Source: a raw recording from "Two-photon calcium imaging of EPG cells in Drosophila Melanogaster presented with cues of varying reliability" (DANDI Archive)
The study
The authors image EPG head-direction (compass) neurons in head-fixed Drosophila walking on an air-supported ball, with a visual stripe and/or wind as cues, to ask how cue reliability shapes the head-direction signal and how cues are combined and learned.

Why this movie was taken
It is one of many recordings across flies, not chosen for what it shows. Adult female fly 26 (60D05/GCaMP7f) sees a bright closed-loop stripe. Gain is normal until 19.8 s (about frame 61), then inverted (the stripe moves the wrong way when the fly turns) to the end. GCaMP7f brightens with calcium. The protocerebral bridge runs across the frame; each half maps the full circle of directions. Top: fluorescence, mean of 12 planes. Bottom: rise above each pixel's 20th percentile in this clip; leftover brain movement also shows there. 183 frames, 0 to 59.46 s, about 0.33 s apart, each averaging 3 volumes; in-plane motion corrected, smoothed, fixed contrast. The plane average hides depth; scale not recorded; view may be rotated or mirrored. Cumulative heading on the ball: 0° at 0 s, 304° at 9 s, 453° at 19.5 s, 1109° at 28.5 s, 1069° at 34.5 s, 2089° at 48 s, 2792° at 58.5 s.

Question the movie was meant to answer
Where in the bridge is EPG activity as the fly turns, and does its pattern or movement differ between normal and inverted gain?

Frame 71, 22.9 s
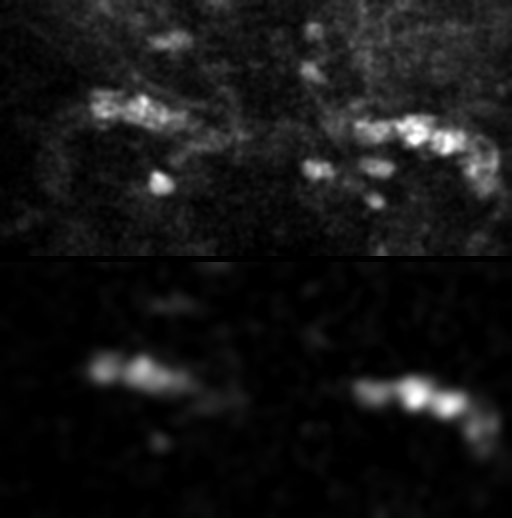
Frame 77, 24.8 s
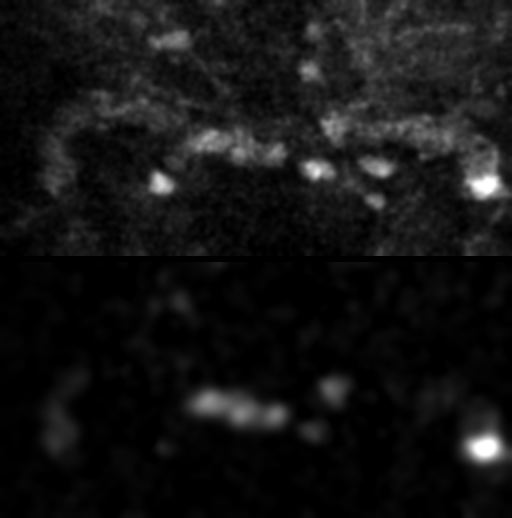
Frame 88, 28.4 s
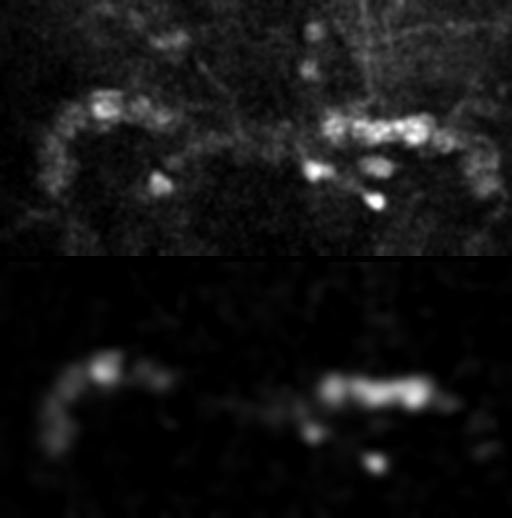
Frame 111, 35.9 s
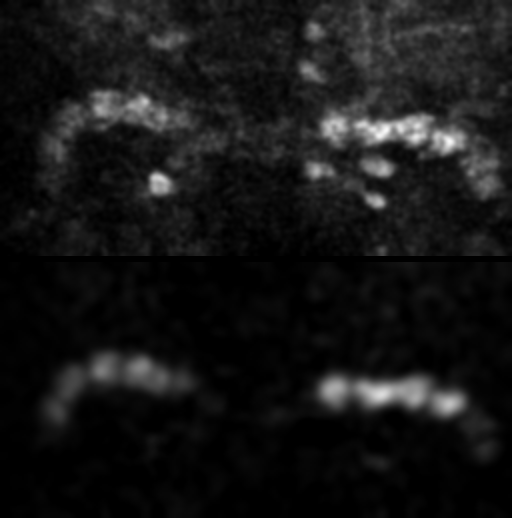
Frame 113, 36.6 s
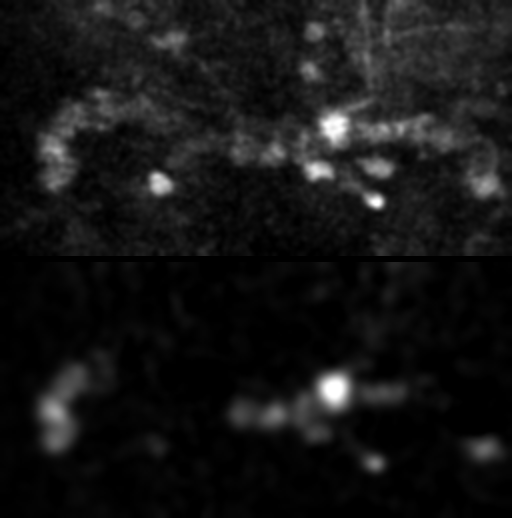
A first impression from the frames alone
Activity in one seam glomerulus at arrival separates crossings from bounces. Seen: the bump reaches the same place from the backward direction six times (lateral tip of the brighter half, medial glomeruli of its partner). At 24.8, 46.1, 52.6 and 57.5 s the brighter half's innermost glomerulus is already active, and the bump goes on backward across the seam. At 20.3 and 40.5 s that glomerulus is dark; the bump sticks, then steps forward (22.9 and 43.8 s). The lateral tip is strongly active in both groups. Inference: co-recruitment of the next ring position may decide whether the attractor escapes across the seam, or it may report how strongly the stripe is pulling ahead at that moment. A trivial reading is that bounced bumps stopped slightly short, and at 46.1 s part of the signal is a trail along the arm. The rule was found after the fact from six arrivals, the first of which began before the gain switch.

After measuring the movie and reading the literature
Compass activity may hint where it goes next
In one fly, when the compass signal reached one edge of its map, the next map position was already partly active in four of four visits that went on and nearly dark in two of two that turned back, but the visits also differed in how far the signal had come, so a forecast is not shown.

First, what is missing or came out against. The claim needs many arrivals matched for bump position, and a perturbation for cause; neither is available. A broader version, that activity on one flank predicts later movement, was positive in 0 of 6 inverted-gain segments, and none of five other flies gave comparable arrivals.

The fly's compass is a ring of neurons copied along the two halves of the protocerebral bridge. The lateral tip of one half and its innermost glomerulus lie next to each other on that ring. In this one movie the innermost glomerulus was partly active at arrival in four of four crossings (0.33-0.52) and low in two of two bounces (0.02, 0.15), and the groups stayed apart for 2 s. That much is seen. One crossing is weak, dipping to 0.17.

Two parts of the reading do not hold. The signal does not belong to one seam glomerulus: it is mirrored in the other half, r=0.98. Nor did all six arrivals reach the same place. At first arrival the site just before the tip was at 0.70 and 0.75 in bounces but 0.22-0.39 in crossings, a wider gap than that of the glomerulus itself. So bounced bumps had, at that moment, come less far. Position may not be everything: later in the second bounce the bump reached as far as in any crossing while the innermost site stayed near 0.06.

The simplest account is that the innermost site reports where, and how broadly, the whole bump lies. It overtakes the tip 1.0-2.0 s after arrival in all four crossings. That the inverted stripe and the fly's own turning pull the bump in opposite directions, and that a bump already over the seam is nearer the next stripe-driven place, are inferences.

Could the data handling have made it? Each frame averages 0.33 s, and mixtures of neighbouring frames fit many arrivals well in both groups, so blurring may contribute. Persistence over three frames in three of four crossings argues against blurring alone. The depth average is unlikely to mimic a mirrored signal. Quiet structures showed no consistent group offset, although two correlate weakly with the signal. Six events, chosen afterwards, allow p=1/15 at best, and 9 to 11 of 15 arbitrary labellings have some separating site.

In the passages I read, the source paper notes unpredictable bump motion early in inverted gain and does not analyse such events. The nearest result, in mice, ties population gain to reset speed. What is left as new is a lead, in one fly.

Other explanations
1. Bounced bumps stopped short, with nothing further forecast. For: R6, L4 and L3 are higher in bounces at first arrival. Against: the second bounce's later frames. About 30%; it shades into the best reading.
2. Chance and post hoc choice: exact p=1/15 before selection; most labellings have some separating site, though only 1-2 of 15 give as large a gap. About 15%.
3. Stronger visual pull ahead: inferred stripe angles at arrival (36, 331 v 35, 61, 51, 73) do not cleanly separate; heading is known only every 1.5 s. About 5%.
4. Averaging over 0.33 s of a moving bump. A mix of neighbouring frames fits many arrivals as well as or better than a single template, in both groups, so it could produce part of a shoulder; R1 persisting for three frames in 3 of 4 crossings argues against it as the whole. Prior R1 decay: dark before two crossings (frames 75, 161), not before the others. About 3%.
5. Depth or brain motion: quiet structures show no consistent offset by group, though one soma was dimmer and correlates -0.39 with R1, and a trachea-like line +0.29. About 1%; the mirrored L7 argues against it.
6. Co-activity decides the route: about 1%, untested.

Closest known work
Nearest: PMC10060160 (opened, passages): in mouse head-direction cells, network gain covaries with reset speed after cue shifts; resets rotate without secondary bumps. Same: population state beyond angle relates to realignment. Differs: global gain, mouse, speed not route.
PMC12321575 (opened, passages): same experiment; bump width relates to remapping per fly, not per transition.
PMC5440168 (opened, passages): fly P-EN bump leads E-PG bump in turns. Differs: other cells, darkness.
PMC11365315 (opened, passages): ring-attractor model with gain settings and averaging/winner-take-all; model only.
PMC9286743: abstract only.
Left as new: only the unproven idea that activity one place ahead forecasts which way round the fly compass goes, from six events.

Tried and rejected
Phase from both halves (includes R1, circular), replaced by left-half phase; phase without R1/L7 is coarse because normal-gain sampling biased the preferred angles. Turn rate and inferred stripe angle: no clean separation. Skew test across movies: null in inverted gain; only fly 23 normal gain positive (r=0.31), some correlations negative. Automatic seam entries elsewhere: mostly small wobbles. Template, site-selection and motion checks: a check. My first draft said arrivals were alike and crossings had R1/L8 near 1; a check contradicted both and they are withdrawn. Second bounce's backward arrival: supported by mid-arm sites lighting in order over frames 121-123, but a short forward hop from R1 is not fully excluded.

